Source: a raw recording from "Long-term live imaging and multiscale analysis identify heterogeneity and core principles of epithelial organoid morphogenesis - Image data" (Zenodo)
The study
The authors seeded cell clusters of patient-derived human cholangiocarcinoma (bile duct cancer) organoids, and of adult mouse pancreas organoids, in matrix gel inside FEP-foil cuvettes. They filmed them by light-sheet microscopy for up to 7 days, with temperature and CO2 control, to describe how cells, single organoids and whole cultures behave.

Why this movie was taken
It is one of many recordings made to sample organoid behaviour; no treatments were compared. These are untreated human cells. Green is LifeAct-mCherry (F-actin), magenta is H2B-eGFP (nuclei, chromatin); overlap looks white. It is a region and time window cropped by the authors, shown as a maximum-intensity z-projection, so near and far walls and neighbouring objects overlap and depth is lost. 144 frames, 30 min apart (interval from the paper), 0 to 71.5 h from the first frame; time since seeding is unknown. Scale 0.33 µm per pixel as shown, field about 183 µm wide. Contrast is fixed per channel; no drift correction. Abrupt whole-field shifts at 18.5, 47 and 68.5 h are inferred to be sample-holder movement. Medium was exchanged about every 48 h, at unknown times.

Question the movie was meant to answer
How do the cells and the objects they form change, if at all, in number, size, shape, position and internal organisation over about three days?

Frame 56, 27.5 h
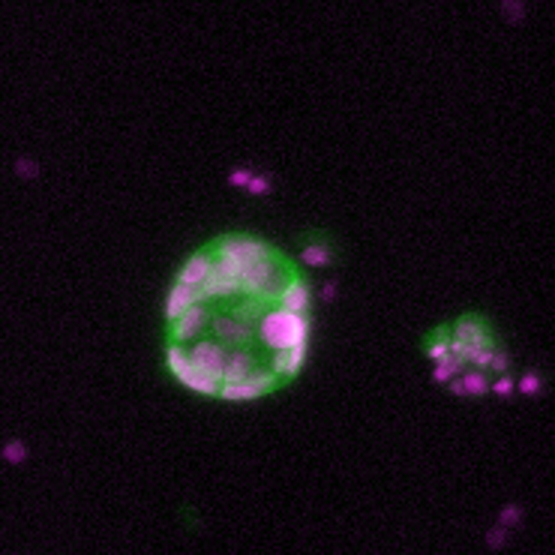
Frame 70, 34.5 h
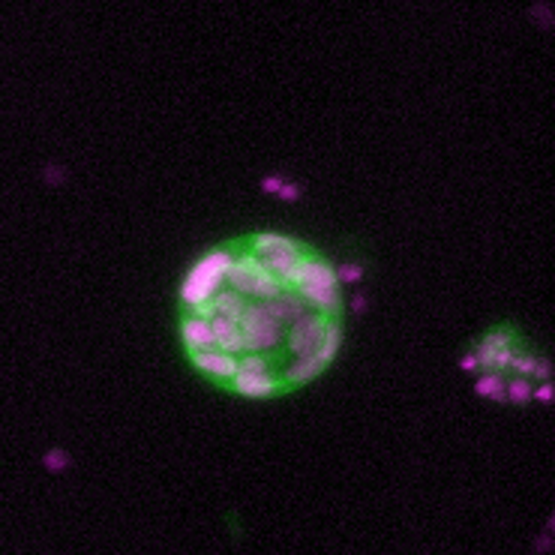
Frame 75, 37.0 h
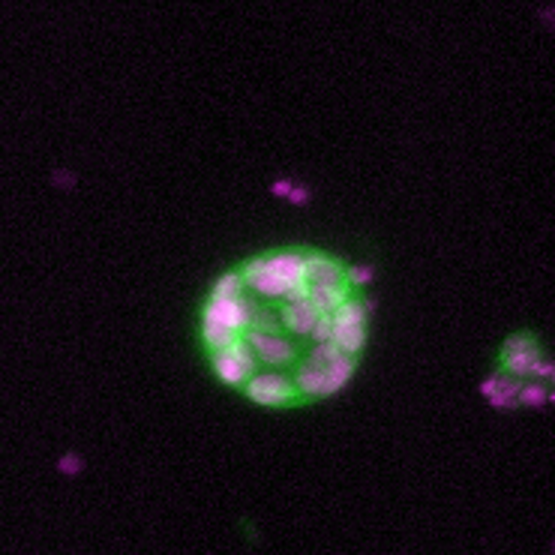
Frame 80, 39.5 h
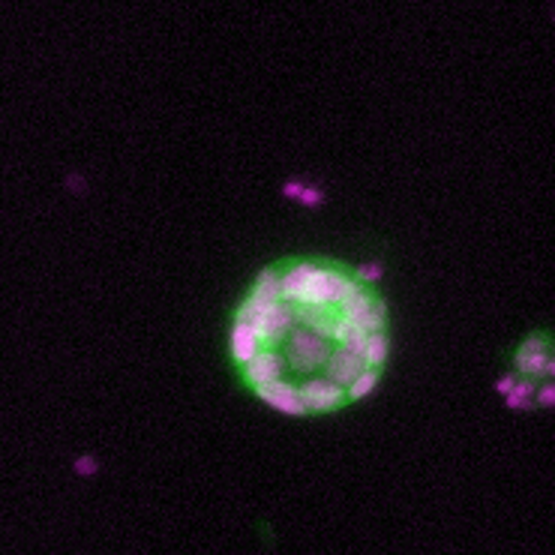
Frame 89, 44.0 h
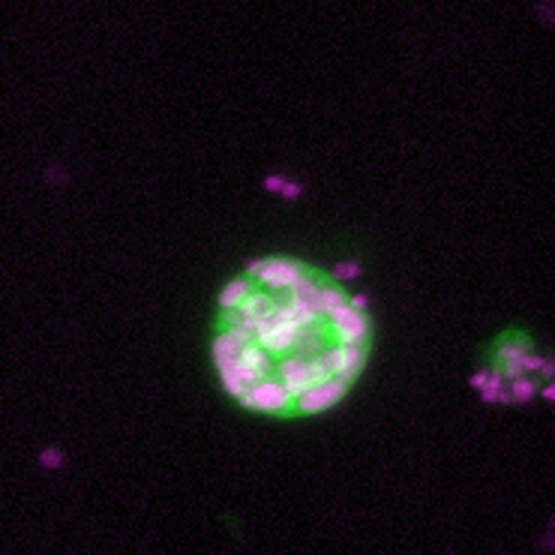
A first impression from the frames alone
Collective wall rotation changes its visible sense several times, with pauses. Seen in frames and notes: rim nuclei move together counterclockwise from about 20 to 31 h, clockwise to about 37 h, counterclockwise to about 46 h, almost pause, then turn weakly clockwise to 56 h, while nearby remnants keep roughly the same arrangement. Established: epithelial spheres can rotate by integrin traction, often persistently. Inference: repeated reversal would be unusual and could mean that planar polarity of crawling is lost and rebuilt, perhaps when cells divide or the lumen drains. A wandering rotation axis would give the same projection, so true reversal is not shown.

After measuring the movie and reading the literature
Spinning organoid tips its axis, probably without reversing
A small bile-duct cancer organoid kept spinning at roughly 14 degrees per hour for about 20 hours; twice the spin seemed to reverse, but this was most likely the spin axis tipping by about 80 degrees and back, after which the spin slowed as the organoid grew.

First the limits: the decisive test, tracking nuclei in the original stacks, could not be run, and near/far brightness does not fit a simple constant-sense reading. All claims concern one organoid.

What the reader saw is real. Rim nuclei move together counterclockwise to about 32 h, clockwise to 37.5 h, counterclockwise to 48 h, then drift weakly clockwise to 57 h. Debris outside keeps its angle within 2 degrees from 28.5 to 46.5 h, so the holder was not turning.

The projection itself could create an apparent reversal: the rim shows only rotation about the viewing axis. I estimated the full rotation by asking which turn of a sphere best moved all nuclear patches, each allowed on the near or far wall. On synthetic spheres this recovers the rotation to about 1 degree per frame. In the movie, in-plane rotation stays at 5.3 degrees per frame or more from 29 to 40 h, through both strong reversals. At the crossings it is 5.5-7.5; 30 of 30 synthetic stop-and-reverse runs gave less than 5, and 30 of 30 synthetic axis swings gave 5.2 or more. So the spin did not stop. The axis tilts about 80 degrees and back between 30 and 40 h. The second crossing has the weaker held-out gain (0.014-0.039).

A projection cannot tell front from back, so an abrupt flip without slowing was tested separately. Nucleus-steps favour an unchanged course by 24 to 16 of 50 at the first crossing and 21 to 9 of 41 at the second; synthetic flips gave 5 to 57 of 70. The first count is weak, and a simpler tracking test was mixed and confounded. I put the tipping-axis reading at about 0.82. The proposed loss and rebuilding of polarity is not supported; what drives rotation or tips the axis is untested. Mitoses near 33 h and a radius drop at 37-42 h are coincidences in one organoid.

Over 20-40 h the shell made nearly one turn, at about 14 degrees per hour. It slows from about 43 h to about 5 degrees per hour, with growth, a holder shift and possible medium change not separable. The weak last reversal cannot be classified. Of two sisters measured, hCCAO_02 rotates slowly and fades, hCCAO_05 hardly rotates; neither shows an established large swing.

The source paper already reports complex rotation that varies between organoids. PMC10039078, opened at the relevant passages, states that the rotation axis is commonly stable but undergoes random reorientations. What remains new is only the setting and one large out-and-back swing, so interest is low.

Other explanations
True reversal with stop and restart: predicts in-plane rotation near zero at the crossings; observed 5.5-7.5 against 1.8-4.7 in synthetic reversals. But the bootstrap lower bound is 4.0 in the 36-38 h window and the held-out gain is small at the second crossing. About 0.05.
Abrupt flip of the in-plane part with no slowing: allowed by the mirror ambiguity, and the brightness change at about 28 and 37 h would fit it. It needs about 150 deg of axis change within about 2 h, and the continuity test goes against it (21 vs 9 at the second crossing; 15 vs 9 near 28 h; synthetic flips 5 vs 57). About 0.06.
Non-rigid flow or rearrangement, or a velocity wave on top: probably contributes (scores 0.6-0.8), as main cause about 0.06.
Holder rotation: excluded by remnant angles for 28.5-46.5 h; under 0.01.
Polarity lost and rebuilt at division or lumen drainage: mitotic figures near 33 h and a radius fall from 29 to 26 um at 37-42 h lie near axis changes, but rotation did not stop. An influence on the axis is untested (one organoid).
Late slowing through growth, crowding, holder movement or medium exchange near 47 h: not separable; slowing had begun by about 43 h.

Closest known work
Nearest: PMC10039078 (Brandstatter 2023, passages opened): tracked rotating spherical tissues; the axis 'is commonly stable, but undergoes random reorientations'. Same: persistent collective rotation with a reorienting axis. Differs: a different tissue; I did not read its supplement, so cannot compare size or speed of reorientations. Left as new: only the setting (human cholangiocarcinoma organoid with a lumen) and one large out-and-back swing.
PMC7903752 (source, passages opened): same culture; reports rotation and its heterogeneity; no axis dynamics found in the passages read.
PMC4686989: abstract seen only; model of coherent rotation of confined sheets.
Wang 2013 PNAS (mammary acini): known only from the source's citation; not opened.

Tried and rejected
Measurements that went against or did not help:
- Near/far brightness: a fixed viewing side should keep one sign. It was positive at 20-26 h, negative at about 28-36 h, positive at about 37-39 h, also with the brightest nuclei removed. This could mean an in-plane flip, or real differences between nuclei carried round by rotation; unresolved.
- Template tracks of mid-disc nuclei: first crossing 1 same, 3 opposite, 5 slow or short of 9; second crossing 3 same, 1 opposite, 3 slow of 7. The z rotation, which itself changes sign, was not subtracted, so this test is confounded; it was replaced by the continuity test.
- Continuity test: several single frames favoured a flip (64, 79, 80, 85).
- Held-out 3D fit did not beat random in-plane directions clearly (difference 0-0.06; tie at 36-38 h, slightly negative at 20 and 24 h).
- Single-interval fits were too noisy. The axis direction at 41-43 h jumps in the fit and is not interpreted.
Windows across the 47 and 68.5 h jumps were skipped; before 20 h the organoid is irregular and was not fitted in windows. The bright nucleus's path round the limb was read by eye, not tracked in depth. Search budget used up.

